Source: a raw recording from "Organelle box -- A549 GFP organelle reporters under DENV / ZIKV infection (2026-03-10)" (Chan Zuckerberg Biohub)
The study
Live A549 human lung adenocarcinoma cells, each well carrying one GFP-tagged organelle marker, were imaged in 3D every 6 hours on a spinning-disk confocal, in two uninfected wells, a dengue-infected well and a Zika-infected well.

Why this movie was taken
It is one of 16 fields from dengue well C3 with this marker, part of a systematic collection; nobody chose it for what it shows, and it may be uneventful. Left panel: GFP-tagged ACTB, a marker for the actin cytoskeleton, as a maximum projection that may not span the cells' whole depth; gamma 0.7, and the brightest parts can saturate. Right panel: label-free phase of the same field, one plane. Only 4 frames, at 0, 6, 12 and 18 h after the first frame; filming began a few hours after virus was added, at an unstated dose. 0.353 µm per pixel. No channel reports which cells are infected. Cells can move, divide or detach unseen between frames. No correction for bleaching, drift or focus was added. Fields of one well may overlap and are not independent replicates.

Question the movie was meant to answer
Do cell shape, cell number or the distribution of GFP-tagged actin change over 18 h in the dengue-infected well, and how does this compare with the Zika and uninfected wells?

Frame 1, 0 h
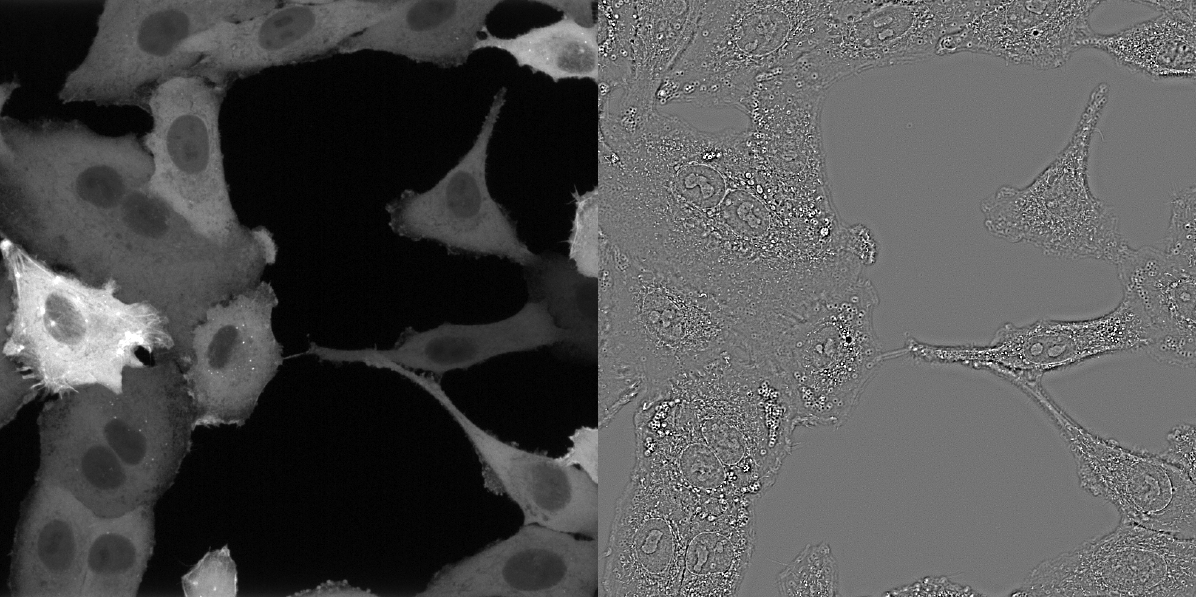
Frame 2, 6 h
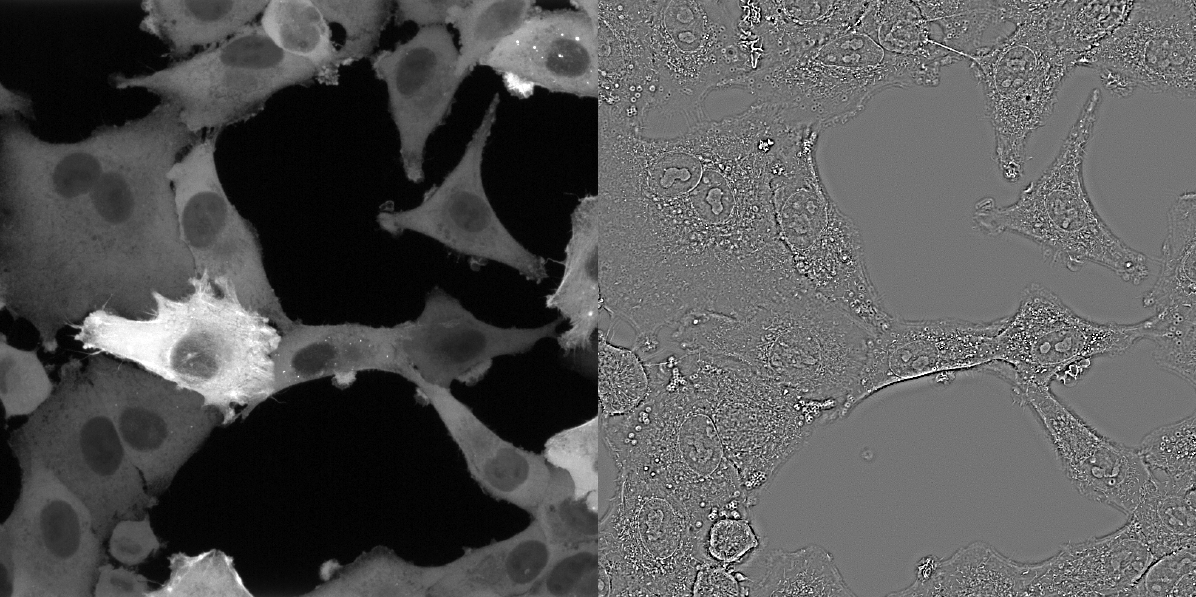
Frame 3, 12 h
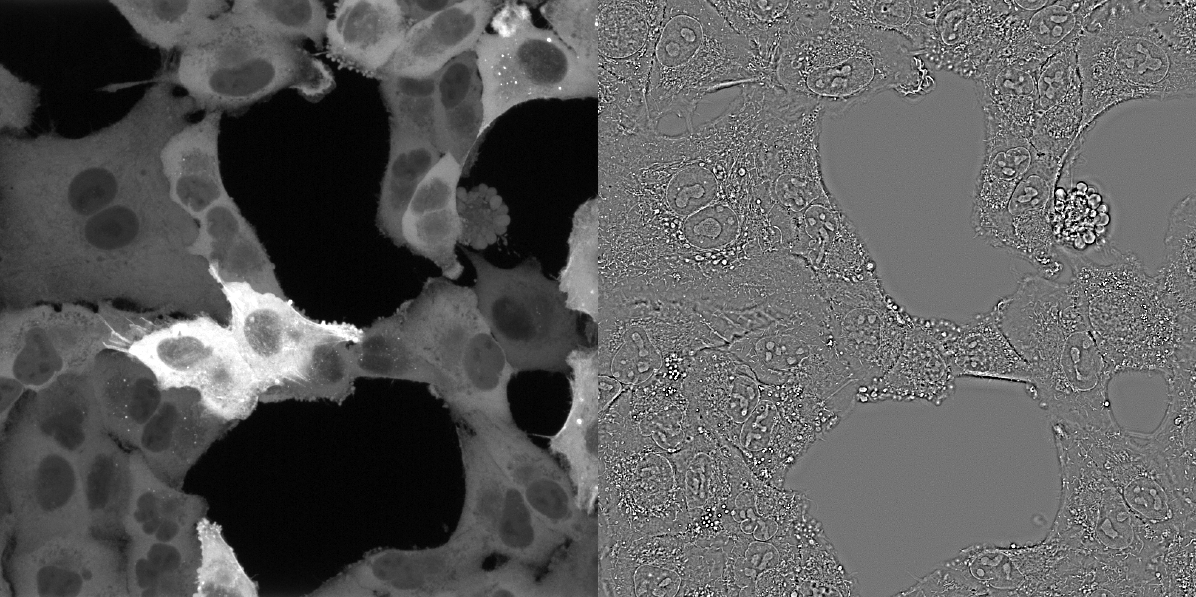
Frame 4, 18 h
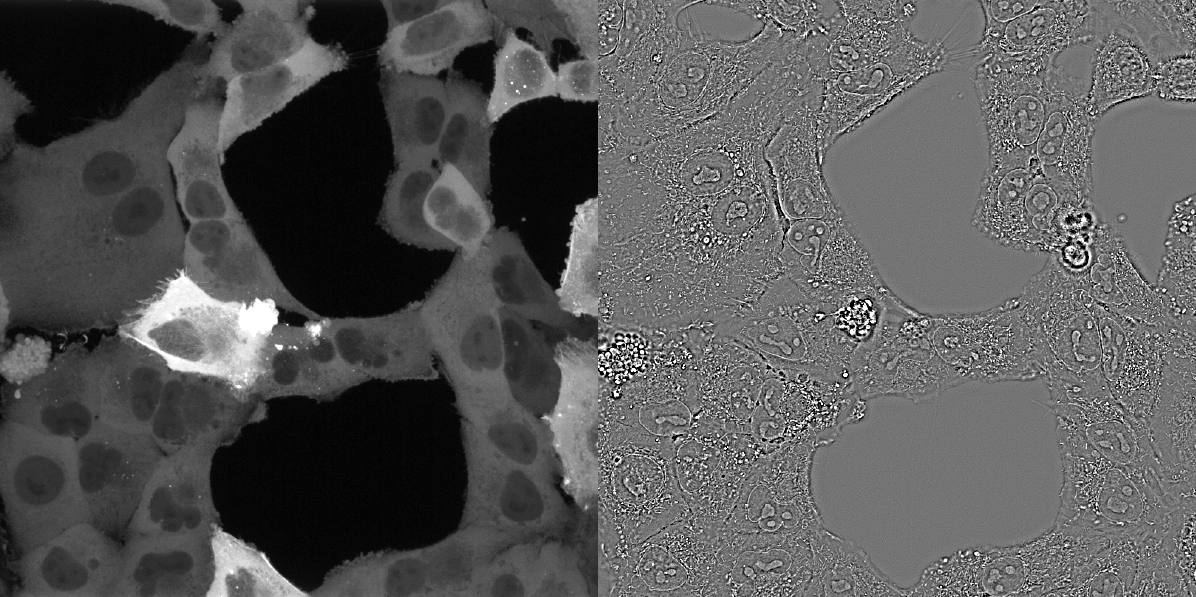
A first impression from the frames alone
Actin-poor, grainy zones beside nuclei, arranged as mirror images in one nuclear pair. Seen: at 12 h and more clearly at 18 h, two closely apposed nuclei in the column each have a dim, ill-defined GFP-ACTB zone on the side facing away from the partner. The zone above the upper nucleus also holds small puncta at 12 h. The very bright cell has a comparable dim zone next to its nucleus. At 0 and 6 h the column cell has at most a faint version. Established: organelle-packed regions (Golgi and centrosome area, dense ER) exclude cytosolic protein, and dengue builds perinuclear ER-derived replication compartments. Inference: the mirror symmetry best fits sister cells with centrosome and Golgi on opposite sides, but a growing virus-remodelled ER zone would also exclude soluble actin. The notes do not describe this, and it is one of the few features here that might report infection without a virus label.

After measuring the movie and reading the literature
Actin-poor patches beside nuclei in dengue-well cells
In two fields of one dengue-treated well, patches beside the nucleus with less tagged actin were clear in about 32 of 80 views of nuclei scored late in filming, against 2 of 89 in three uninfected fields; whether the virus causes them is untested.

What cannot be tested here comes first: no virus stain, no ER or Golgi marker, no z-stack and only one dengue well. The finding is a difference between a few fields, not a shown effect of infection.

At 12 and 18 h, two apposed nuclei in the column each have a patch of cytoplasm, on the side facing away from the partner, where GFP-actin is 55-66% of bright nearby cytoplasm; against dimmer cytoplasm the drop is smaller (72-79%). There is no patch at 0 h and at most a faint one at 6 h. The earlier single nucleus is about twice the area of each later one, so an unseen division is likely, and daughters with organelles on opposite sides would give the mirrored layout. The bright cell has a similar zone by eye. Extra graininess was not confirmed.

Do such zones mark infection? I scored shuffled tiles with the movie hidden. At 12 and 18 h, clear zones were counted in 37 of 85 tiles from two dengue fields and 2 of 89 from three uninfected fields. Rechecking coordinates, at least five positives repeat a cell already counted, leaving about 32 of 80: about 21 of 34 in DENV_12 and 11 of 46 in the main movie. Uninfected repeats were not removed. At 0 h the counts run slightly the other way (1/20 against 3/19). The late gap remains in crowded areas.

Against it: the automated area measure agrees in its medians but its fraction of large zones does not separate the main movie from one uninfected field. The Zika field has few zones (2/25). DENV_12 shows some zones already at 0-6 h. Scoring was by one partly blind rater. No field-level test can reach significance. The maximum projection may not span the cells, so height or sampled depth could contribute; similar sharpness between wells does not exclude that.

Flaviviruses are reported to gather ER into a perinuclear compartment, on one side of the nucleus at the centrosome for West Nile and Zika viruses in A549 cells. Japanese encephalitis virus gives perinuclear ovals seen live without label, with identity confirmed by staining. That packed membranes exclude diffuse actin here is inference. The first reader's two options are not exclusive, since viral membranes can gather where the centrosome sits.

Verdict: the dim zones are real, and clear ones were commoner late in the two dengue fields than in three uninfected fields. A viral membrane compartment leads (about 50%) without proof; for the column pair, ordinary daughter-cell organelle packing is at least as good. Next: score all 62 ACTB fields blind, one count per cell, then stain for dsRNA or NS3 with ER and Golgi markers. The record reports nothing on this.

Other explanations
1. Ordinary Golgi/centrosome/organelle packing with no viral part (about 30%; for the column pair alone, at least as good as the viral reading). For: zones occur in uninfected cells (3/19 at 0 h, 2/89 late); the mirrored layout fits daughters of a division. Against: the late excess in the two dengue fields, not removed by local crowding. Not tested: no Golgi marker.

2. Well difference, or the projection/focal range (about 17%). For: one dengue well; the archive's maximum projection may not span the cells, so cell height or the depth sampled could make or hide zones; DENV_12 has compact, crowded cells. Against: fine GFP detail over mean is similar (0.031-0.034 in DENV_12, 0.034-0.036 main, 0.029-0.039 uninfected), but this does not measure cell height, so the rival is weakened, not excluded.

3. Out-of-plane nuclear lobes (about 3% overall; higher for the lower column zone at 12 h, 0.189 against nucleus 0.177). Against: zones are mostly brighter than nuclei, and in DENV_12 phase shows several outside the nuclear outline.

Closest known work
Nearest: PMC11496782 (opened, passages read): label-free phase of live Vero cells shows large perinuclear ovals in Japanese encephalitis virus infection, matched to convoluted membranes by NS3 and an ER marker. Same: live cells, perinuclear, no virus label. Differs: virus, cell, contrast; identity was tested there and not here.

PMC13288479 (opened): West Nile and Zika replication vesicles cluster on one side of the nucleus at the microtubule-organising centre in A549 cells (West Nile about 16% of infected cells at 16 hpi, 65% at 24 hpi). Same: cell line, one-sided, similar hours. Differs: fixed and immunostained; no dengue result in the passages read.

PMC10754076 (opened): flaviviruses including dengue concentrate ER in perinuclear main replication compartments, rising from 16 hpi for Zika. Differs: ER marker, HeLa cells.

PMC9640912 (opened): dengue raises perinuclear ER signal in live imaging.

PMC10766649 (opened): Zika moves F-actin TOWARD the perinuclear region, opposite in sign, fixed cells.

PMC8435300 (opened): Zika viral factories by electron tomography in glioblastoma cells.

Left as new, if it holds: seeing such a region as a dim patch in diffuse GFP-actin in a dengue well.

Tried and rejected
Granularity of the zones: no consistent excess, so 'grainy' was dropped. Crowding as the cause: stratified, difference remains. Focus: similar fine detail; cell height not measurable.

Automated zone area: medians agree in direction, but 39% of score-0 nuclei exceed 15 µm2, the fraction above 15 does not separate main from uninfected1_8, and uninfected1_11 at 0 h has median 24 and mean 44 µm2, above the main movie at 0 h (10 and 15).

Hand scoring, weaknesses found on recheck: repeats of one cell (tiles 9/46, 61/104, 80/98 and 87/123 of; 46/52 of); a few tiles were centred on the zone itself, so cells with zones had an extra chance of being picked; three tiles of a check were never shown or scored; one rater, who had seen most movies and already knew the first count when scoring the second set.

Automatic nuclear area leaked at some thresholds. Lobed nuclei as an infection sign: seen in uninfected fields too, not pursued.

